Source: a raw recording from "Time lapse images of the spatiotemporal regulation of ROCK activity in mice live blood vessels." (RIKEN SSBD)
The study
Subcutaneous arterioles of living mice were imaged by two-photon microscopy before and after focal laser ablation. Mice expressed a FRET biosensor for ROCK, ERK or PKA, or a calcium sensor in smooth muscle; some received fasudil, hexamethonium, atropine or PBS.

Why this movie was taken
It is one vehicle-control recording (ROCK sensor, PBS) from the set comparing treatments. One optical plane, 0.284 µm/pixel, field 145 x 36 µm; 38 frames, 5.01 s apart, 0 to 187 s. Top: grey, total sensor fluorescence (structure, not activity); blue, second-harmonic signal of collagen or striated muscle (inferred). Bottom: FRET/CFP ratio relative to baseline, blue 0.8, green 1.05, red 1.3 (higher = more ROCK activity); dim where signal is weak, grey where a detector saturated. Frames 1-10 are baseline; 11-13 are black (no images); ablation falls in this pause (inferred), its moment and position not given; imaging resumes at frame 14 (67 s). The sensor is in many cell types. The ratio is uncalibrated, unreliable in burned tissue and flowing blood, and can shift by several percent with focus. Smoothed; no motion or focus correction.

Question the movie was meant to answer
In a PBS-treated mouse, do the arteriole's shape and the ROCK sensor ratio differ before and after ablation, and if so where and when?

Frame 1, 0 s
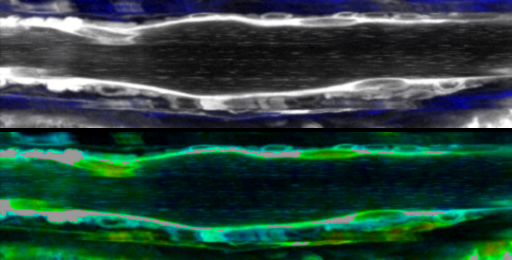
An arteriole is a muscular tube that sets blood flow by changing its calibre. Here it is cut lengthwise: blood streams through the dark lumen as fine streaks, and a thin, sensor-rich lining, probably endothelium, bounds it. Long oval swellings in that lining are probably endothelial cell bodies or nuclei. Outside it, rounded and blocky profiles are probably smooth muscle cells that encircle the vessel and so appear in cross-section, with second-harmonic-bright tissue beyond.

In smooth muscle, calcium drives myosin phosphorylation, while RhoA-activated ROCK inhibits myosin phosphatase and so sustains contraction. In endothelium, ROCK raises actomyosin tension and loosens junctions (PMC12650322). Focal ablation will test whether injury changes calibre and ROCK activity, locally or along the wall; PBS leaves the pathway undrugged.

At this baseline moment the vessel is open and perfused. Its lumen is about 20 µm at its widest and nearer 10-11 µm where a swelling of the lining projects inward, so the calibre is uneven before any injury. The sensor ratio is mostly low to intermediate, somewhat higher in the oval swellings than in many outer profiles. Because the ratio is uncalibrated, that pattern may reflect cell type or compartment rather than ROCK differences, and saturated stretches of lining cannot be read. Each site is best compared with itself over time.

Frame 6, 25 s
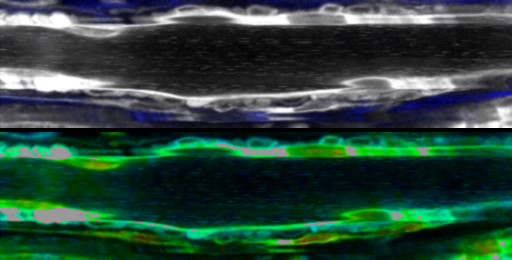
The arteriole holds its resting calibre: blood still streams through a lumen about 20 µm at its widest and about 12 µm beside the inward bulge, with no sustained constriction or dilation. The lining does change appearance, looking thick at 5 s, thin at 15 s and thick again by 25 s on both walls. Endothelium is unlikely to swell and thin that way so quickly; breathing or pulsation probably moves different depths of the wall through the plane.

These shifting sections clarify the anatomy. The outer cells on one wall now form ring-like profiles, supporting smooth muscle cut across its circumferential wrap. Several rings and lining swellings have dim interiors and brighter rims, probably nuclei surrounded by sensor-rich cytoplasm.

Ratios rise in some swellings and outer patches, but fluctuate with the section, while the muscle rings stay comparatively low. This gives no convincing evidence of ROCK activation, and sets the baseline variability that any injury response must exceed.

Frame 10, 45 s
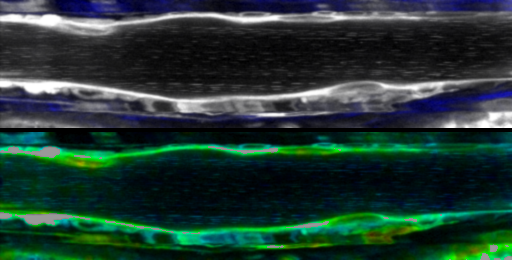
The arteriole remains open and perfused through this last baseline frame, with no resolved vasomotor response. The lumen measures about 23 µm at its widest, against roughly 21 µm at 25 s, but the lining also becomes thinner and sharper and the outer muscle layer changes shape. Tissue movement, probably breathing or pulsation, explains this combination better than relaxing muscle.

The earlier depth-shift explanation is probably incomplete: straight-sided lining cells at 25 s and striped, wavy-edged muscle profiles at 45 s suggest the wall also moved while being scanned, stretching cells, so some blocky shapes are not true anatomy.

ROCK ratio stays within baseline variation. In the inward bulge it is raised at 25-30 s, lower at 35-40 s and raised again at 45 s, following the changing section, while the muscle layer stays mostly low. Injury effects must therefore persist across frames and exceed about 2 µm in calibre.

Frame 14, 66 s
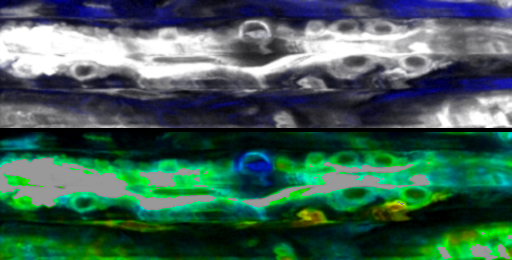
The arteriole has closed down hard across the imaging pause, probably because ablation triggered smooth muscle contraction. Its roughly 22 µm lumen is reduced to slits, and both outer borders have moved inward, from about 28 to 19 µm apart mid-vessel. The wall has thickened: muscle cells now bulge as plump profiles around dim, probably nuclear, interiors, and sensor-rich lining appears crowded into the former lumen. A shift in plane could exaggerate this, but both borders closing in favours real constriction.

A bright-rimmed, roughly 9 µm round structure in one wall probably marks the burn; its very low ratio is unreliable as a ROCK readout. A dark, low-ratio pocket beside it may be damaged wall that has lost sensor as much as remaining lumen.

Readable muscle rims are low to intermediate, at most about 3-4% above baseline along the wall beyond the burn, and an outer high-ratio patch already existed. Strong constriction is thus seen with little ROCK rise in readable muscle, although saturation hides much of the lining and the pause hides which change came first. In vascular muscle generally, ROCK raises calcium sensitivity and helps sustain tone (PMC12650322), so calcium may dominate now.

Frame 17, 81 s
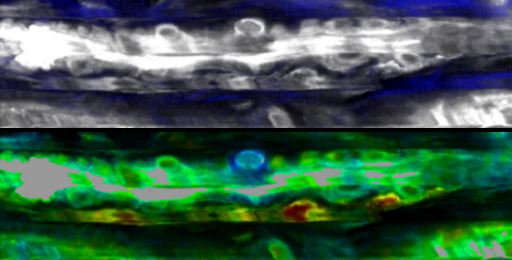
The arteriole is still tightening: the wall opposite the burn draws inward step by step, cutting outer width mid-vessel from about 19 to 15 µm. The lumen slit thins to a hairline and the pocket beside the burn becomes smaller and less dark, so little open channel remains in this plane. Smooth muscle is probably still shortening, although a shift in plane could contribute.

As the wall withdraws, a space outside it comes to hold blocky, sensor-containing cells, probably adventitial or other perivascular cells. Their ratio is the highest in view. One patch already present at 66 s climbs steadily, favouring a real ROCK rise there, but others enter the section or are dim.

Muscle responds less clearly: the wall on the burned side shifts modestly toward intermediate ratio, while some rings opposite stay low. ROCK may therefore be starting to support the contraction, but this is within focus error.

The round burn structure fills with signal and changes shape; its ratio remains uninterpretable.

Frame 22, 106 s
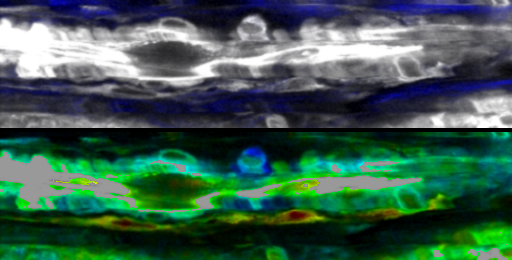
The constriction is giving way locally: a stretch of arteriole about 20 µm along from the burn reopens while the lumen beside the burn and beyond stays closed. The slit there widens slightly by 91 s, opens abruptly by 96 s and reaches roughly 9 µm by 106 s. Both walls bow outward and outer width recovers from about 13 to 17 µm, while a round muscle profile is drawn out along the vessel. This favours real distension, probably blood pressure pushing into a segment whose muscle is yielding, though changing cell profiles elsewhere show the plane also moved. Flow streaks are not clear, so through-flow is unproven.

Readable burned-side muscle falls from intermediate toward low ratio, in the reopening segment and, more slowly, beyond the burn. Having edged up by about 5% at the tightest moment, it now drops with tone, which is what ROCK briefly supporting the contraction would produce, but a change this small could also come from focus. Muscle facing the burn across the lumen behaves differently: from 96 s it sinks to about 5% below baseline, perhaps through damage from the laser as much as lost ROCK activity. The perivascular cells stay high as the returning wall flattens them, so their signal is not tracking muscle tone.

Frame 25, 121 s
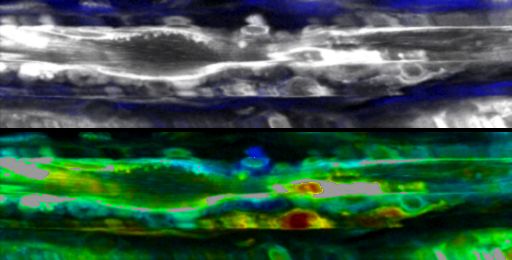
The arteriole's relaxation is spreading along its length, and blood is probably moving through it again. The reopened segment widens from about 9 to 11-12 µm and, mainly from 116 s, joins a channel to one side, while the segment beyond the burn also opens. Fine streaks return in both stretches. The passage beside the burn remains narrow and crowded by sensor-rich lining, so continuous flow past it is unproven, and calibre is still about half of baseline.

Pressure probably stretches the yielding wall, leaving muscle profiles flatter; abrupt changes in outer profiles show that plane shift and scan motion contribute. Small beads edge the burned-side lumen, possibly folded or blebbing endothelium, or adherent platelets, and by 121 s a separate bright bead lies at the burn's luminal edge.

Muscle beyond the burn is back near its baseline ROCK ratio, giving no sign of sustained activation, and muscle facing the burn stays mostly below baseline. Perivascular cells remain high and appear plumper, probably partly from resectioning. A lining cell beyond the burn rises too, but saturation around it makes that uncertain.

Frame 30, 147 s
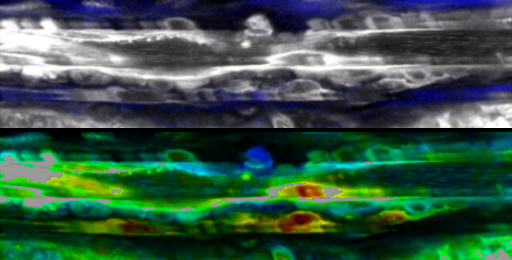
The arteriole's relaxation has slowed to a plateau, leaving it open but narrowed. The reopened segment holds at roughly 10-11 µm, about half of baseline, and the stretch beyond the burn gains at most about 1 µm. The clearer change is beside the burn: from 131 s a channel runs between the burn and the projecting lining cell, with fine streaks in the lumen on either side, so flow probably now passes the injury. Remaining muscle tone or crowded lining could be holding the calibre down. A bead about 2.5 µm across stays at the burn's luminal edge despite the flow, perhaps an adherent platelet or a cell fragment.

Muscle ROCK ratio stays low to intermediate, lowest in the muscle facing the burn, so any residual tone has no visible ROCK rise behind it. The projecting lining cell remains high across these frames, strengthening the earlier hint of endothelial activation, though nearby saturation still limits it. Perivascular cells stay high, including some about 35 µm along from the burn, while their shapes change with the section.

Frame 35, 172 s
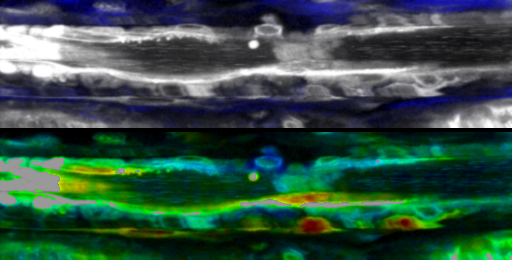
The arteriole widens a little more, but a tissue mass now interrupts its lumen just beyond the burn. Away from the injury the channel gains about 1-2 µm, most clearly beyond the burn, and fine streaks persist on both sides; this is barely above baseline variation, so relaxation is slow at most.

The mass, a faint haze on the burned side at 147 s, reaches toward the opposite wall by 167-172 s as the projecting lining cell flattens beneath it. An oblique section of a still-constricted wall segment is probably the simplest explanation, since its low-to-intermediate ratio resembles muscle, but a platelet plug would also fit. My inference of flow past the injury is therefore less secure.

The burn-side bead brightens but stays just under 3 µm across, holding its place despite apparent flow, so it is probably tethered.

Muscle ratio stays low to intermediate, and below baseline facing the burn. The lining now carries the change: the cell opposite the injury stays clearly above baseline lining even as it thins to a band, and from 157 s a stretch of burned-side lining about 40 µm from the burn also rises in several frames. Endothelial ROCK may thus be responding well beyond the burn, though section and saturation affect both sites. Perivascular cells remain high, so the raised ROCK readout stays separate from muscle tone.

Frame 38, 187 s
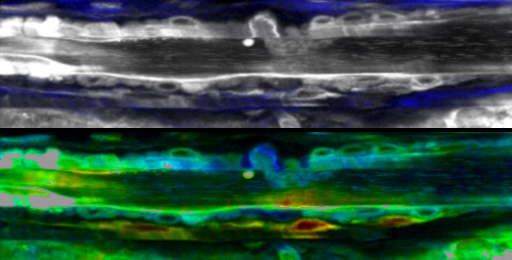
The arteriole ends the recording open but only partly relaxed. Its channel is about 11-13 µm away from the injury, roughly half of baseline, with blood streaks on both sides of the burn. From 182 s the opposite lining lies farther out, leaving a gap of roughly 5-6 µm beneath the mass. Outer profiles change in the same step, so some of this is a new section rather than dilation.

In the last frame alone, at 187 s, the burn's rim appears open toward the lumen, and the grainy mass looks continuous with its interior. The rim has changed shape with the section throughout, so this may be a new cut rather than a rupture, but it weakens my preference for an oblique wall section: damaged wall or a platelet plug anchored at the injury is now at least as likely. The bead stays put, splitting briefly at 182 s, probably from scan motion.

Muscle ROCK ratio remains low to intermediate, while perivascular cells stay high. The lining cell opposite the burn becomes diffuse as the section changes but is still raised, and the more distant burned-side lining peaks at 182 s before fading with the new section at 187 s. Overall, this movie shows constriction and partial recovery without a sustained muscle ROCK rise; the lasting high ratios are in perivascular cells and, less securely, in lining.

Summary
An arteriole sets blood flow through smooth muscle tone. Calcium triggers contraction, and ROCK is known to sustain it by inhibiting myosin phosphatase (PMC12650322). From 0 to 45 s, this vessel stayed open and perfused, with a lumen of about 20-23 µm at its widest and only motion-related changes. When imaging resumed after the pause, its walls had closed to slits around a probable burn (66 s), and they tightened further by 81 s.

From 96 s the constriction gave way, first about 20 µm along from the burn, then along more of the vessel by 121 s, probably as blood pressure stretched yielding muscle. Recovery then slowed. At 187 s much of the channel was about 10-13 µm wide with blood streaks on both sides of the burn, while one end stayed narrower. A tissue mass and a bead persisted at the injury.

Readable muscle showed at most a brief rise of about 5% at the tightest moment and no sustained one; perivascular cells stayed high from about 76 s, and parts of the lining rose later.

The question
Partly answered. Shape clearly differs: the open vessel at 0-45 s is tightly constricted at 66-81 s, reopens unevenly from 96 s and remains about half its baseline width at 187 s. The burn's position and the timing suggest ablation as the cause.

The ratio differs most outside the muscle. Perivascular cells exceed baseline outer patches from about 76 to 187 s, most strongly in one near the burn. A lining cell opposite the burn is high from 121 s to the end, and lining about 40 µm away rises in several frames from 157 to 182 s. Burned-side muscle beyond the burn peaks near 76-81 s and is close to baseline again by about 111-121 s, which could be ROCK following tone or a focus effect. Muscle facing the burn is mostly about 5% below baseline from 96 s, possibly through laser damage. Section changes, focus, saturation and the pause limit the small muscle changes. One PBS movie cannot show treatment effects.

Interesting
1. Perivascular cells keep a high ratio while muscle tone falls. Fibroblasts, macrophages or pericyte-like cells may sense injury or stretch independently of muscle. Other vehicle and control recordings in this set also show high perivascular or lining ratios after ablation. Confidence is moderate that the signal is raised, low on identity and cause. Test: cell-type-specific sensors, volumetric imaging, and a ROCK-insensitive sensor as control.

2. Reopening begins in one short segment beside tissue still closed. Muscle there may relax earlier, or pressure may overcome a weaker segment. Confidence is fairly high in the pattern, low in the mechanism. Test: fast three-dimensional imaging of smooth muscle calcium with blood-flow tracking, repeated with the burn at different positions.

3. A mass appears continuous with the opened burn in the last frame, and a nearby bead holds its place despite apparent flow. They may be a platelet plug, or damaged wall and cell fragments. Confidence is moderate that the bead is attached, low that the mass is, and low on composition. Test: label platelets, fibrin and endothelium, and repeat after platelet depletion.

